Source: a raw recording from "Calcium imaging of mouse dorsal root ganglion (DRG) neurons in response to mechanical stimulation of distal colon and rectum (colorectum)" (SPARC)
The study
The authors image whole DRGs ex vivo, still connected to the distal colon and rectum, to characterise how colorectal sensory neurons respond to mechanical and chemical stimuli and where those neurons lie across thoracolumbar and lumbosacral ganglia.

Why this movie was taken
It is one of many recordings covering different ganglia, mice and stimuli, and was not chosen for what it shows. It is the L1 DRG of mouse 20200414 (female, 17.5 weeks, zymosan group). VGLUT2 sensory neurons express the calcium sensor GCaMP6f (brighter when calcium rises); widefield. The stimulus, read from the file name, is mucosal shear (fluid flow along the colorectal lining); its onset is not recorded. Only a small share of a ganglion's neurons serve the colon. Top: fluorescence as deposited, reduced in size. Bottom: same field, aligned, showing each spot's rise over baseline relative to its surroundings (black none, white 4%), lightly smoothed in space and time. It hides field-wide changes; focus shifts, movement or debris can also light it up, and rings or crescents are probably dust. 175 frames, 0 to 34.8 s, one kept in 12, so brief events can be missed. Scale not recorded; the record's pixel size and frame rate do not fit this file.

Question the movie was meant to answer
Do any neurons in this ganglion change calcium during the recording with mucosal shear, and if so which, when and for how long?

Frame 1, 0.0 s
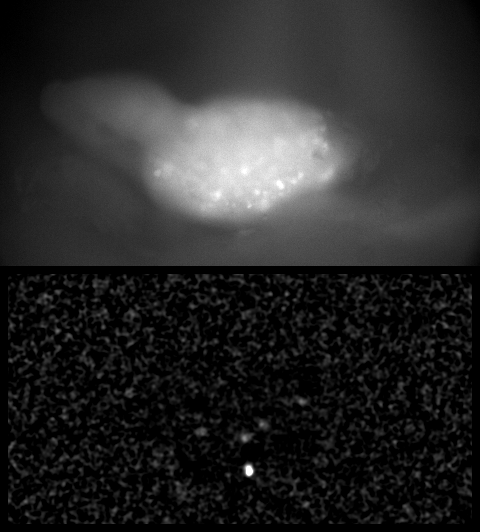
The L1 dorsal root ganglion is a packed cluster of sensory cell bodies. Each neuron has one axon that splits, with one branch running to a target such as skin, muscle or viscera and the other to the spinal cord. The paler stalk joining the ganglion is probably a nerve or root. In colonic afferents, shear on the mucosa can open mechanically gated channels in the endings. Spikes that reach the soma open voltage-gated calcium channels there, and GCaMP6f in the VGLUT2 neurons brightens. The experiment asks which few somata respond, here in a mouse from the zymosan group, where colonic afferents may be sensitised.

Most of the ganglion shows no local calcium rise now. The bright somata along one margin of the raw image are mostly dark in the rise map, so their brightness probably reflects resting calcium, indicator level or depth. One small soma near that margin is already well above its baseline, and four other spots, one matching a bright soma mid-ganglion, are faintly raised. With stimulus onset unknown, the strong cell could be firing spontaneously, recovering from earlier activity or already answering shear. The faint spots could also be early bleaching or focus drift, so their time courses must decide.

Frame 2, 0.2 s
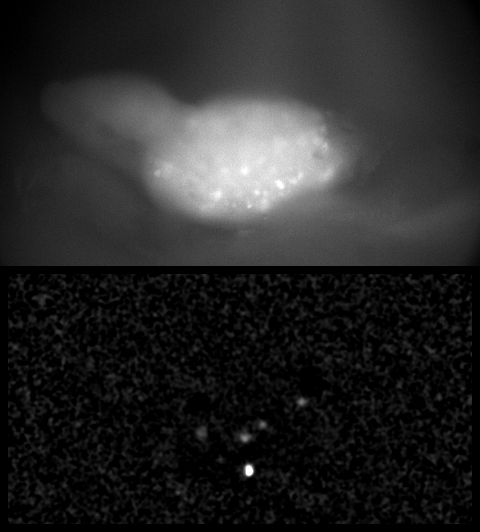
The same five spots stay raised and no new soma joins them, so the ganglion's activity has not visibly changed over this fifth of a second. The small soma near the margin still exceeds the map's 4% ceiling, which hides any modest rise or fall in its calcium. Its persistence doesn't yet show continued firing: after a burst, GCaMP6f in a soma commonly takes several tenths of a second or more to fade, as calcium is pumped out or taken up by the endoplasmic reticulum and mitochondria.

The four weaker spots hold their places while the surrounding speckle dims, which makes random noise a poorer explanation for them, although smoothing in time partly links neighbouring frames. They could be neurons with slightly elevated calcium, but slow bleaching or a small focus offset would also look this steady. Nothing here marks the arrival of shear.

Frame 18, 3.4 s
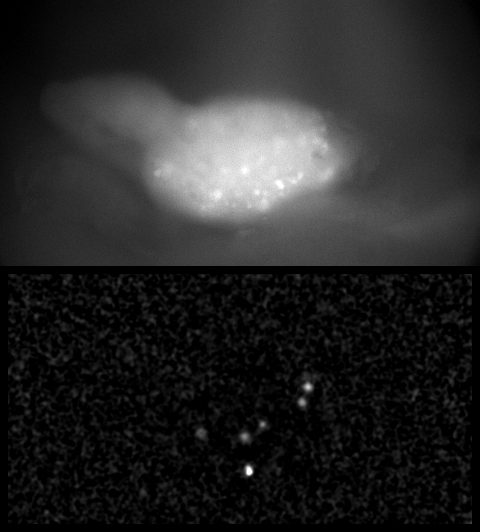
Two neighbouring neurons, toward the end of the ganglion away from the stalk, now change calcium one after the other. The first, one of the four faint spots, climbs between about 0.4 and 1.0 s, stays high until roughly 2.0 s, then partly fades. The second emerges beside it from about 1.5 s and is still rising at 3.4 s, when it is the brighter of the two. A focus shift or bleaching would hardly move adjacent somata in opposite directions, so each has probably fired its own spikes and let calcium in through voltage-gated channels.

The small marginal soma still exceeds the ceiling, but in the raw image its rise falls to about half by 3.0 s and then steps up again from 3.2 s. Pumps and stores are probably clearing calcium between sparse spikes or short bursts, so the cell is slowing and has not stopped. The other three spots change little and remain ambiguous. Shear could drive these staggered rises, but so could spontaneous firing, and no shared onset tells them apart.

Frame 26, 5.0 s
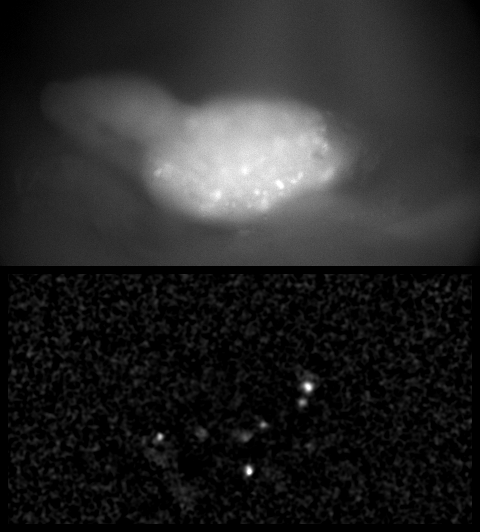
The second of the paired neurons keeps accumulating calcium. It climbs from 3.4 s until its centre nears the map's ceiling, while its neighbour wavers a little lower. A rise sustained for about three seconds outlasts a single spike's transient, so this cell is probably firing repeatedly. The small marginal soma declines until about 4.6 s, then steps up again at 4.8 s, as a fresh spike or short burst would produce on top of continuing clearance.

At the stalk-side end, a new spot is faint from about 4.0 s and jumps by 4.8 s beside a bright soma. It is compact and rises several per cent in the raw image, so calcium entry is the likeliest cause. A diffuse haze along the nearby ganglion edge and a sideways smear of the mid-ganglion spot appear at the same time, so a small local movement may add to it. The rest of the ganglion neither shifts measurably nor loses sharpness, which argues against a general change of focus. Shear flow or a colonic contraction might tug on the tissue through its attached nerve, but that is a guess, and the haze does not date the stimulus. A faint blip also flickers among the bright marginal somata near 5.0 s, too weak to judge.

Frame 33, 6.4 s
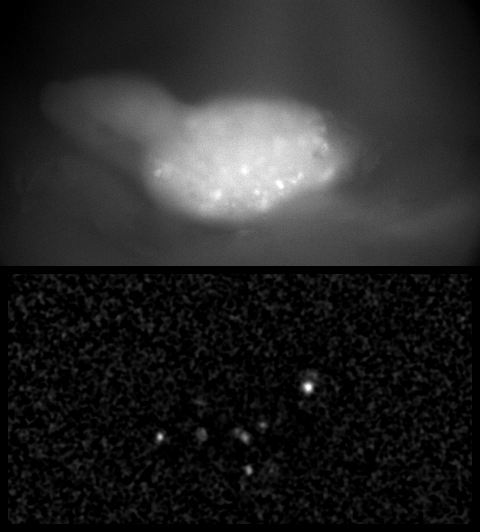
The active neurons are now diverging. The second of the pair stays near the map's ceiling with a bright core, so calcium entry probably still matches or exceeds clearance, as repeated firing would produce. Its neighbour fades to a trace by about 6.0 to 6.4 s, closing a transient of several seconds. The small marginal soma drops well below the ceiling, mostly after 5.6 s. The raw image shows this as the latest part of a decline under way since about 1 s and broken by brief step-ups, so its spikes have probably become sparser while pumps and stores remove the calcium.

The stalk-side spot outlasts the haze, which is gone by about 5.6 s, and peaks near 6.0 to 6.2 s before easing. Its persistence without the haze strengthens the case for a real calcium rise. Mid-ganglion, a faint second spot separates beside the first; it could be another soma or residual displacement. These opposed time courses look like individual firing, with no common response to shear.

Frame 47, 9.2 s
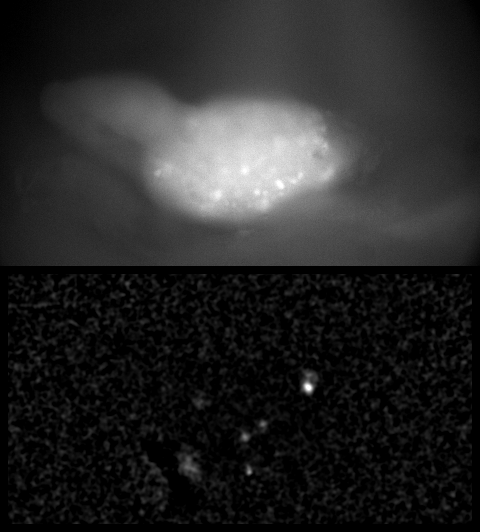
The stalk-side neuron ends its calcium transient after a second surge. It dips at 6.8 s, brightens sharply from 7.0 s to a peak near 7.5 s, then fades to background by about 8.8 s. With no haze around that surge, a new burst of spikes is the likeliest cause, and the fall over about a second fits clearance once firing stops.

The second of the paired neurons stays near the ceiling, so calcium entry probably continues. The broad, partly ring-like patch touching it lies on the side away from its partner, which stays at background. That patch has risen and held in step with the bright soma, so light scattered or blurred from it, or from a larger cell just beneath, explains it better than a separate neuron. The small marginal soma sinks but steps up again near 7 s and near 8.5 s, like the sparse spikes seen earlier. Deeper in the ganglion, one faint spot fades while another emerges weakly, too weak to call firing.

At 9.2 s a ragged patch with a dark band appears at the ganglion's edge. It is wider than a soma and extends beyond the tissue, so movement or drifting material is likelier than calcium. Nothing yet ties these separate time courses to shear.

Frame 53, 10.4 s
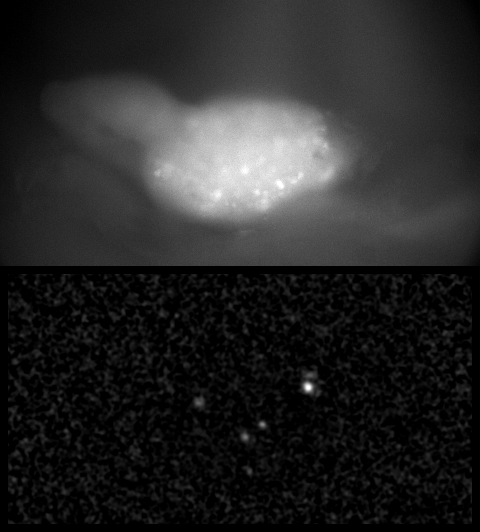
The small marginal soma continues its recovery. By 10 s its rise is down to roughly a tenth to a fifth of its starting level, ending the main part of a slow decline, as expected if spikes have become very sparse and calcium is being pumped out. The second of the paired neurons does the opposite: it has stayed near the ceiling for about six seconds, probably because continued firing keeps replacing the calcium it clears. The partial ring beside it weakens only slightly along with it, which still fits blurred light from that cell, while its former partner stays at background.

Deeper in the ganglion, the weakly emerging spot becomes more compact and slightly brighter. It persists after the ragged edge patch vanishes by 9.8 s, which makes a soma slowly gaining calcium more plausible, though a small focus change could also sharpen it. The two mid-ganglion spots stay raised. The patch's brief life fits passing movement or material. The neurons still share no onset that would mark shear.

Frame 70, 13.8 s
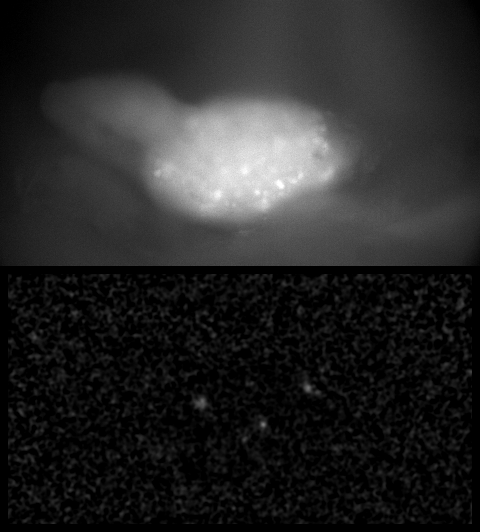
The second of the paired neurons is finally recovering. Its calcium falls from near the ceiling at 10.4 s to a modest rise by 13.8 s, so its firing has probably slowed or stopped, letting pumps and stores clear the load. The decline takes over three seconds, slower than the one to two seconds in which GCaMP6f usually returns to baseline in these somata (PMC6513768), so spikes may be tapering off. The ring-like patch beside it fades in step.

On this cell's other side, a third far-end spot emerges from about 10.4 s. It peaks at 11.4 s and again near 12.0 s, when another spot flashes for about a second among the bright marginal somata, where a fainter blip appeared near 5.0 s. Both are nearly gone by 12.6 s, and the far-end one faintly returns at 13.8 s. They are compact, fixed and several per cent high in the raw image, without haze, so brief bursts in two neurons are likelier than a shift at the edges of bright cells.

The two mid-ganglion spots now diverge: the one matching the bright soma fades while the other persists, which makes residual displacement less likely for both. The deeper spot stays weakly raised. Overall activity is subsiding, with no shared onset to mark shear.

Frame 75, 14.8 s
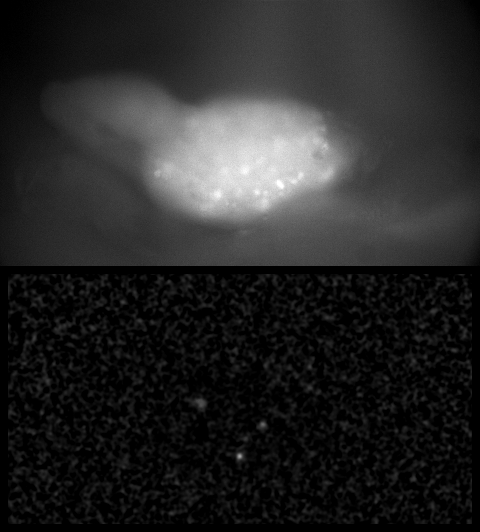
A second small soma among the bright marginal neurons is now loading calcium while the second of the paired neurons finishes recovering. The marginal cell is at background until about 13.8 s, hints at a rise by 14.2 s, then climbs to become the brightest spot by 14.8 s. A fresh burst of spikes is the likeliest cause. It is a different cell from the one active at the start, lying about two soma widths away, and that first cell has only now returned to background. Faint haze along the stalk-side edge at 14.0 to 14.2 s suggests a slight local shift, but it has gone by 14.4 s while the compact spot keeps growing, which favours calcium.

The paired neuron sinks to a weak residue, so clearance has nearly caught up with the long load. The small spot beside it flickers at 14.0 s and falls back, perhaps another short burst. The deeper spot and the persisting mid-ganglion spot stay weakly raised. One neuron starting as another ends still looks like individual firing, and a single onset cannot date the shear.

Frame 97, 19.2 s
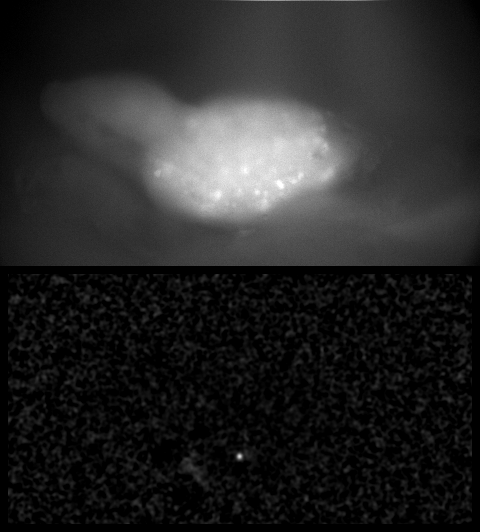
The small marginal soma that began loading calcium near 14.2 s is still active and has entered a second, larger surge. Its signal holds until about 16.4 s, sags by 17.6 s, then climbs from 18.0 s to its highest level so far near 19.0 s. Spiking probably slowed enough for clearance to pull calcium down, then resumed or sped up. The spot stays compact and fixed, so movement is a poor explanation.

The weaker signals die away. The persisting mid-ganglion spot fades from about 15.6 s and is gone by about 19 s, and the deeper one sinks close to the speckle by 19.2 s, ending slow rises that could be calcium or focus drift. At the far end, the long-active neuron keeps a faint residue until about 17.4 s, which a few late spikes or slow clearance could leave, and the small neuron beside it pulses briefly near 15.2 and 16.2 s.

A broad, ill-defined patch comes and goes along the stalk-side margin from 17.6 s. Its streaked shape suggests tissue shift or out-of-focus light, although buried somata cannot be excluded. With one clearly active neuron, there is still no group response to shear.

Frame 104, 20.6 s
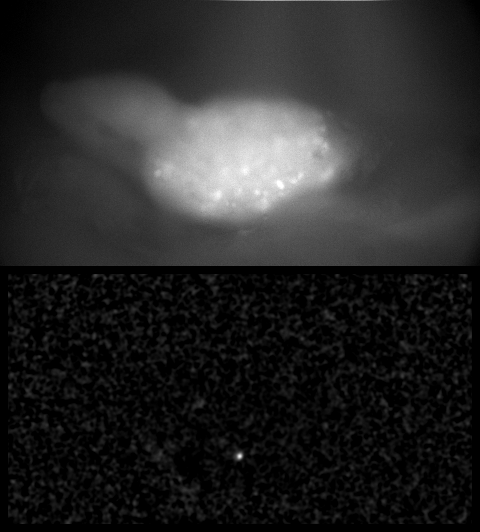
The small marginal soma keeps its calcium high through this interval, with a modest dip around 20.2 s and a recovery by 20.6 s. The second surge has therefore become a plateau, probably because continued spiking lets in calcium about as fast as pumps and stores remove it. The dip could be a brief slowing of spikes, but it is small enough that a slight focus change could also cause it.

The broad stalk-side patch weakens at 19.6 s and is gone by 20.0 s. Such quick, joint loss across an area wider than a soma favours tissue shift over calcium clearing from buried neurons. Faint haze returns nearby at 20.4 to 20.6 s, around an abnormally dark area, as small displacements would produce.

The deeper spot in the stalk-side half strengthens slightly from 20.0 s, at the place where it had sunk close to the speckle by 19.2 s. A neuron regaining a little calcium would fit, as would slow focus drift, and it is still barely above the speckle. One neuron carries the clear activity, and none joins it to suggest a shared shear response.

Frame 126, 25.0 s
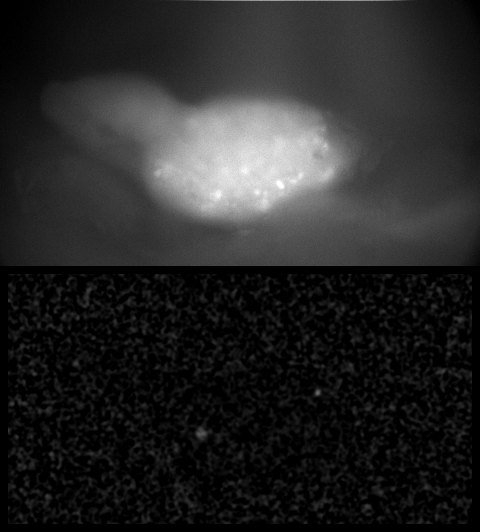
The small marginal soma is ending about ten seconds of raised calcium. It stays bright until 22.0 s, drops by 22.4 to 22.8 s, then fades to a small residue by 25.0 s, as expected if firing becomes sparse and clearance overtakes calcium entry. The haze along the stalk-side margin strengthens by 22.0 s and vanishes with that first drop, so a local shift may have exaggerated it, but the soma's continued fade afterwards favours falling calcium.

The weak deeper spot persists to 22.8 s and is nearly gone by 23.6 s, never strong enough to establish firing. A broader spot returns in the stalk-side half from 24.2 s and is clear at 25.0 s, at the place of the faint stalk-side spot present from 0 s until about 9 s. That recurrence makes one deeper, blurred soma loading calcium again more plausible, though focus drift revealing it is not excluded. At the far end, a compact spot rises and wavers from 22.4 s and is clearest around 25.0 s. It is the small neuron beside the earlier pair that pulsed at 11 to 12 s, so this is probably its renewed firing. Neither onset marks shear.

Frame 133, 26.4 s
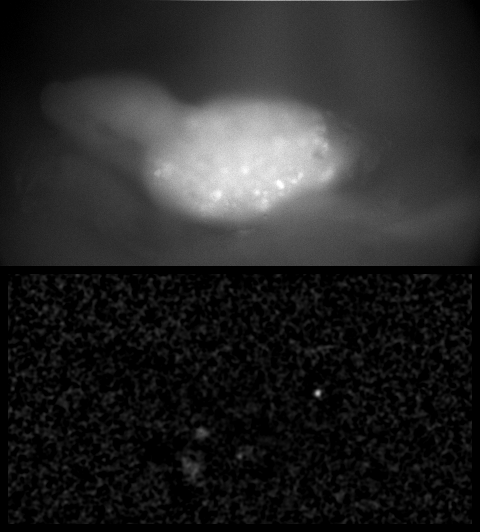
The small neuron beside the earlier far-end pair is now loading calcium in earnest. Its signal climbs from about 25.4 s to become clearly the brightest spot by 26.4 s. Persistence in one place with a steepening rise suggests that its spiking has become more frequent, so calcium entry outpaces clearance. It lies just off the long-active cell of the pair and is a third soma, the one that gave brief pulses at 11 to 16 s.

The broader stalk-side spot has also lasted, cresting near 25.8 s and then easing. It was there before the nearby disturbance at 25.8 to 26.4 s, so a blurred, deeper soma with modestly raised calcium is plausible, though slow focus drift could look similar. That disturbance, a ragged patch wider than a soma beside an abnormally dark area at the ganglion's margin, looks more like a small tissue shift than firing. The second marginal soma, which had fallen to a small residue by 25.0 s, is faintly raised again from about 25.4 s, so it may not have gone fully quiet. The far-end neuron's rise began before the shift, and it still gives no shear onset.

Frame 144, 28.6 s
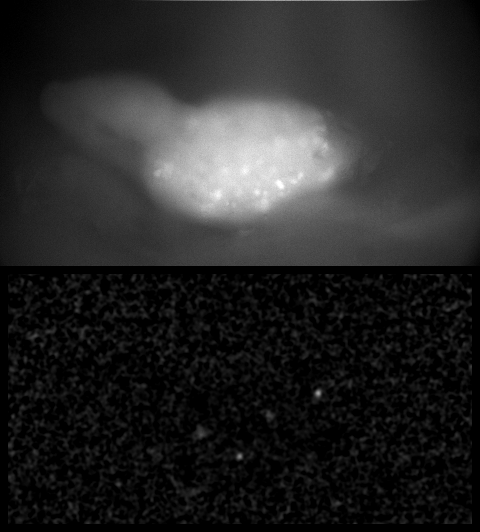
The second marginal soma fires again while the far-end cell keeps its calcium raised. The marginal cell's faint residual signal holds until about 27.2 s, then climbs to a clear, compact peak around 28.2 s and eases slightly by 28.6 s. The rise over about a second in a fixed spot fits a burst of spikes opening voltage-gated calcium channels, and its place shows it to be the cell that was active from 14 to 25 s. A disturbance at the nearby margin, gone by 26.8 s, returns weakly at 27.6 to 27.8 s, but the neuron stays bright after it vanishes again, which argues against movement alone.

The far-end neuron remains raised but a little below its peak, probably because continued firing still nearly balances clearance. The broader stalk-side spot is almost level, so firing and slow focus drift both remain possible. Another weak spot creeps up between mid-ganglion and the far end from about 27.5 s and is visible by 28.2 s, too recent to judge. The two clearer rises began about two seconds apart, so they overlap without a common onset that would mark shear.

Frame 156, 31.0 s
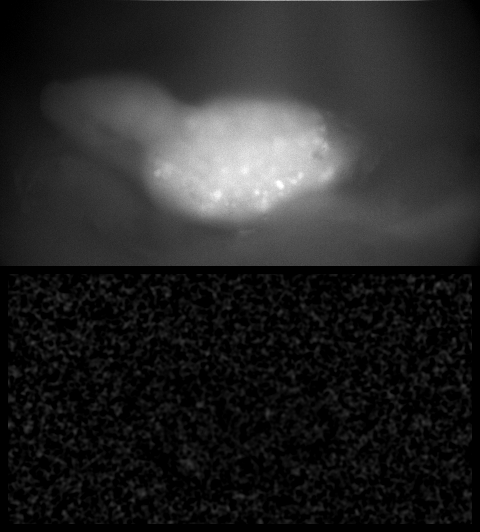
The ganglion falls quiet as both active neurons finish their calcium transients. The second marginal soma goes first: its signal drops from 28.6 s to about a third of its peak by 29.4 s and leaves a trace afterwards. A rise and fall of roughly two seconds fits a short burst followed by clearance. The far-end neuron outlasts it, staying raised until about 30.0 s and falling close to background by 30.8 s, about five seconds after its main climb began, so its firing was probably longer. A spot among the bright marginal somata flashes for about half a second near 30.2 s, where brief pulses appeared at 5.0 and 12.0 s, so one neuron there probably fires occasional short bursts.

Part of this fading may be optical. Several spots dip together at 29.2 to 29.4 s and partly recover, when the tissue makes a very small sideways shift, and a patch beside a dark area at the margin flickers at 29.8 s. Movement could therefore have sharpened real falls in calcium.

The broader stalk-side spot fades from about 30.2 s and sinks close to the speckle by 31.0 s, and the weak spot nearer the far end dims too; neither is established as firing. This near-joint ending does not date when shear stopped.

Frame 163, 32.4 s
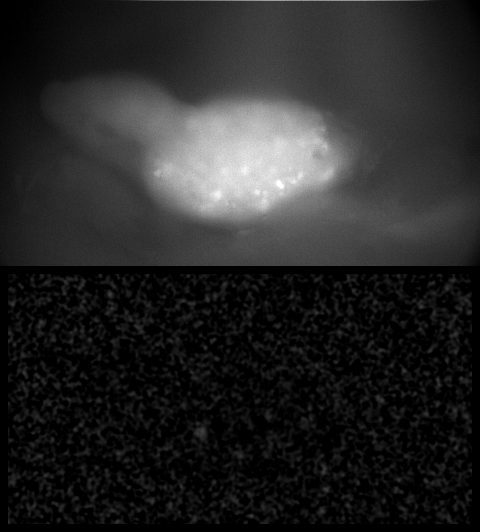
The ganglion stays almost silent, so the neurons that fired earlier have probably cleared most of their calcium and not started again. The far-end cell shows no renewed rise, and the second marginal soma keeps only a faint residue.

The broader stalk-side spot is the only soma-sized signal that clearly gains strength. It re-emerges by 32.2 s and holds at 32.4 s, still far below the ceiling, at the same place as the spot that sank by 31.0 s. A deeper neuron slowly regaining calcium, its signal blurred by overlying tissue, would look like this. No edge haze accompanies it at these times, which makes a large tissue shift less likely, but linked frames of a weak signal cannot exclude a slight focus change. The weak spot between mid-ganglion and the far end also persists without growing. A fainter patch closer to the margin comes and goes, and another weak spot deeper in the ganglion fades, neither strongly enough to indicate firing.

With no coordinated onset, this quiet cannot tell us whether shear is on or off.

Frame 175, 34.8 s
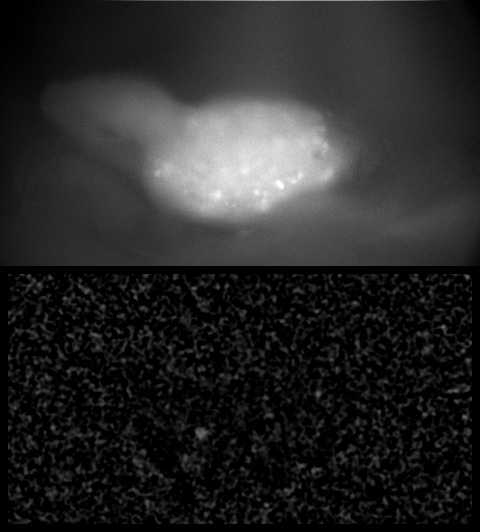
Two neurons probably gain calcium as the recording ends. In the stalk-side half, the broader, deeper spot stays put, wavers until about 33.6 s, then strengthens from 34.0 s, still far below the ceiling. Sparse spiking that slightly outpaces clearance would fit. Haze near the margin at 32.8 s passes without moving it, which makes a tissue shift less likely, though slow focus drift remains possible. At the far end, the small neuron active earlier brightens again from about 34.2 s, probably starting another burst. The weak spot between mid-ganglion and the far end also creeps up, but too little to call firing. Speckle is stronger across the whole field at 34.8 s because the last frame is averaged less, so only the strengthening already visible by 34.6 s counts.

Over the recording, about six somata showed convincing rises, from pulses of about a second to loads of ten seconds or more: two marginal cells, three far-end cells and one stalk-side cell. Their scattered onsets suggest individual firing. Without the stimulus time, shear-driven and spontaneous activity cannot be separated within this recording, nor can these cells be identified as colonic afferents.

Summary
An L1 ganglion packs sensory somata whose axons reach skin, muscle and viscera. Spikes reaching a soma open voltage-gated calcium channels, GCaMP6f brightens, and pumps and stores then clear the load. Most neurons stayed dark in the rise map, and a few rose at scattered times. A small marginal soma began at least 10% above baseline and recovered mostly by 10 s and fully by about 14 s. Step-ups at 3.2 and 4.8 s and near 7 and 8.5 s suggest that it still fired sparsely. At the far end, one neuron rose by 1 s and faded by about 6.5 s. A second rose from 1.5 s, stayed near the ceiling until 10.4 s and had mostly recovered by 14.8 s. A third, beside it, pulsed between 11 and 16 s, was active from about 22.5 to 30.5 s and rose again at the end. A stalk-side neuron was active from about 4 to 8.8 s. A second marginal soma rose from 14.2 to 25 s and fired again near 28.2 s. Another marginal spot flashed near 5, 12 and 30 s.

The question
The movie answers partly. About six somata change calcium convincingly, for one to more than ten seconds. Shear cannot be assigned as the cause from this recording: its onset is unknown, one cell was already raised at the start, and onsets are scattered. Other recordings of this ganglion help a little. The sites of the first marginal soma and of the first two far-end neurons also light up, more weakly or blurred, early in the other shear recording but in neither distension recording. They are candidates for mucosal afferents, the class that answers shear but not distension (PMC6513768). The third far-end neuron is active in both distension recordings and the stalk-side neuron in one, so they are either broadly mechanosensitive or spontaneously active. Two recordings per stimulus, at different focal planes and without timing, cannot settle this.

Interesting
First, three neighbouring far-end somata were active at different times. After chemical colitis in mice, satellite glia couple more and neuron-neuron coupling rises from 0.7% to 12.1% of neurons (PMC4602093), but lags of seconds make independent firing at least as likely. My confidence in coupling is low. Gap-junction blockers and faster imaging with stimulus timestamps could test it.

Second, the second far-end neuron and second marginal soma each held calcium high for many seconds. GCaMP6f in these somata usually recovers within 1 to 2 s, and transients summate above 0.5 Hz (PMC6513768), so repeated firing is likely, though release from stores could prolong the signal. Simultaneous soma recording, sodium-channel block and store depletion would separate these.

Third, a broad stalk-side spot occupies one place from 0 to about 9 s and from 24.2 s almost to the end. Two recordings focused at another depth show a compact, much brighter active soma there, so it is probably a real neuron out of focus here. Whether slow focus drift adds to its changes is unsure. Confocal or two-photon stacks with a calcium-insensitive reference dye could decide.

